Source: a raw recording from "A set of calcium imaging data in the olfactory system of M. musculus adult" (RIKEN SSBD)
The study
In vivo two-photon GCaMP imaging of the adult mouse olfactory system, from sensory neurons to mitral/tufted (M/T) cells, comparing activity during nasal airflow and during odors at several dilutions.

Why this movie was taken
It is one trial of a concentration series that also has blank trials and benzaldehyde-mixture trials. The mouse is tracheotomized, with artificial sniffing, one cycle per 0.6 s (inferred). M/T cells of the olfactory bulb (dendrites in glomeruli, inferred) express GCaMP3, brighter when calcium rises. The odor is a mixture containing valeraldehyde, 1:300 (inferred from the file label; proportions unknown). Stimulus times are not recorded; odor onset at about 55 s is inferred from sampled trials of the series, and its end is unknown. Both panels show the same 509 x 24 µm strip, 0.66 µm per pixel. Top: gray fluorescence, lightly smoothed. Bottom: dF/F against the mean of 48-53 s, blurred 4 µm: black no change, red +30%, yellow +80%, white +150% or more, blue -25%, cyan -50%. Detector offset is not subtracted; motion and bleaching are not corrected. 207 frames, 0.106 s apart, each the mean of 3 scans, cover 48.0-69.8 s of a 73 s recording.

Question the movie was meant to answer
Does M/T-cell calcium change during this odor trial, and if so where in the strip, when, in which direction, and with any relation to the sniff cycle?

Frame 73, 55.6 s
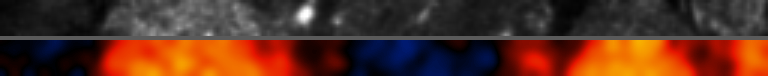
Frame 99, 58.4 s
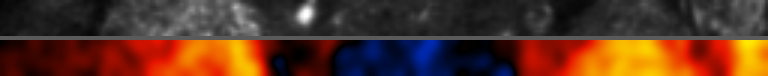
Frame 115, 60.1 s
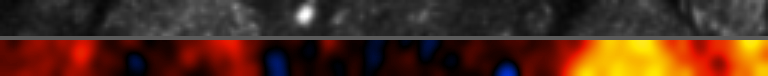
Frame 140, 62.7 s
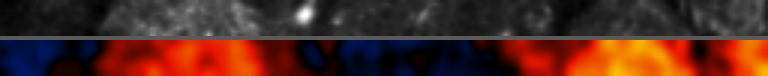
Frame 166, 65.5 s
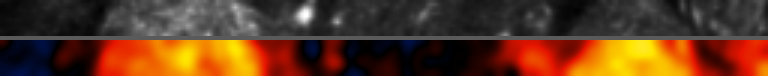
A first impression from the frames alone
The tuft's M/T dendrites lose their response during odor, then activate a second time just after the probable odor end. Seen: tuft calcium peaks near +100-130% at 56.3-56.7 s, falls to about baseline by 61.3-62.1 s, then climbs over about 3 s to +70-85%, while the dim territory beyond the ring stays high. According to the notes, benzaldehyde-mixture trials repeat this, more weakly at higher dilution, and a blank does not. Inference: strong odor may silence the tuft's input by depolarization block, desensitization or presynaptic inhibition, and the input recovers as odor thins. Stimulus timing is inferred, so an off-response or a change in delivered concentration remains possible.

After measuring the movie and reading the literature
Strong odor silences a glomerulus; activity returns afterwards
In one odor-processing unit of one mouse's smell centre, the two strongest odor trials caused a burst of activity that faded almost to nothing while the odor was probably still on and came back about a second after it probably ended, a pattern already published for very sensitive units.

The decisive tests are missing: these movies hold no odor trace, no sensory-axon imaging, no drug and no repeated dilution. What follows is one tuft in one mouse, one trial per condition; cause is inferred.

The broad tuft is probably one glomerulus filled with mitral/tufted-cell dendrites. In the main movie its calcium jumps to +168% per sniff when odor arrives, drains over nine sniffs to +2% by about 62 s while neighbouring territories stay active, then climbs to +97% and is still +61% when the movie stops. The whole tuft takes part, and both rises have the same pixel pattern. The observation stands.

Near-complete loss occurs in 2 of 4 odor movies, the two strongest. At 1:2700 and 1:8100 the tuft keeps about half its peak, as it does in the blank. The second rise occurs in 4 of 4 odor movies (98, 100, 72, 36%) and not in the one blank. The blank has a weaker, broad response of its own, from airflow or contamination; these movies cannot tell.

Processing could not have made this. Three-scan averaging and 4 um smoothing blur only about 0.1 s and a few micrometres, against changes over seconds and 90 um; loss and return ratios do not change with assumed black level. The excerpt ends at 69.8 s, so the end of the return is not seen, and percentages are not absolute.

A dip in delivered odor is unlikely: at Bz 1:900 two other territories drop at odor end and stay low while the tuft climbs. Late in strong odor the tuft's sniff-locked signal is small and early; afterwards it is larger and later. That fits input cut short in each sniff, an inference; the lead is also present at 1:2700, so it may be ordinary concentration advance.

PMC11633753 already reports near-complete adaptation of the most sensitive glomerulus at strong odor, in mitral/tufted dendrites and sensory terminals, with a rebound, and assigns it to depolarization block; GABA-B and D2 antagonists did not remove the adaptation. I rate block about 60% for the loss.

Several measurements go against it as the whole story. The return appears at 1:8100 without prior loss; its delay does not grow with strength; the peak is not smaller at strong odor; the tuft does not fall clearly below baseline. The ring, the flank and, briefly, the dim territory also dip and return. An off-response of the bulb, described in PMC8474650, or a flow change with residual odor, could contribute.

The source paper was not found, so whether it plots these traces is unknown. The core finding is real and already known; the return at weak odor and the phase lead remain open.

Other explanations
1. Off-response made in the bulb (release from inhibition, rebound firing): about 25% as main cause of the return. For: second rise in 4 of 4 odor movies including 1:8100; PMC8474650 reports on-and-off glomeruli, dynamics not seen in input. Against: the return lasts over 7 s, is sniff-locked and is larger at stronger odor.
2. Transduction adaptation or desensitization without block: about 15% for the loss. For: gradual fall over 5 s. Against: does not by itself give a return within about 1 s. These movies cannot separate it from block.
3. Presynaptic GABA-B/D2 inhibition: about 8%. Against: in PMC11633753 blocking these receptors left the adaptation. Not tested here.
4. Delivered concentration dips and rises: about 5%. Against: at Bz 1:900 the left and right territories stay up through the tuft's loss, then drop and remain within -13 to +10% while the tuft climbs. Not excluded for one component of the mixture.
5. Flow or valve change at the end: likely behind the brief shared dip near 62 s. It does not alone give the second rise, absent in the one blank.
6. Motion, focus, bleaching, display: about 1%.

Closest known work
Nearest: PMC11633753 (opened), Sci Adv 2024. Same: two-photon GCaMP of M/T dendrites in anesthetized mouse; the most sensitive ('primary') glomerulus changes from sustained to near-completely adapting at strong odor, with delayed rebound after odor; the adaptation is also in sensory terminals; assigned to depolarization block. Differs: ethyl tiglate, GCaMP6f, no sniff-phase measurement in the passages read; response below baseline, smaller peak at strong odor and longer rebound delay with strength, none of which I see clearly. Whether this tuft is a 'primary' glomerulus is unknown.
PMC8474650 (opened): M/T glomeruli with on and off responses (28/500 measurements), complexity not seen in input; no loss-and-return dose series in the passages read.
PMC8059884 (opened): adapting and suppressive glutamate drive varies with odor and concentration and matches M/T calcium; supports an input origin.
PMC4585128 (opened): glomerular habituation mainly peripheral, citing Lecoq 2009 on high concentration; moderate odors, no return.
PMC6397952 (opened): M/T spike responses to concentration decreases.
PMC6666444 (Lecoq 2009): tried, not in the open collection.
Left as possibly new: return at weak odor, and the growing sniff-phase lead.

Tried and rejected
Motion, saturation, repeated frames and display scaling as causes: rejected. Shared concentration dip: unlikely from areas in the same frames. Purely global flow change at odor end: not enough for the return, absent in the blank. A first phase script crashed at 1:2700 and was rerun. Right and left areas as replicates of the loss: they do not show it. That the blank is silent: wrong; it has a broad weaker response. Could not be run: photoionization trace, input imaging, drug block, repeats at one dilution, other mice.

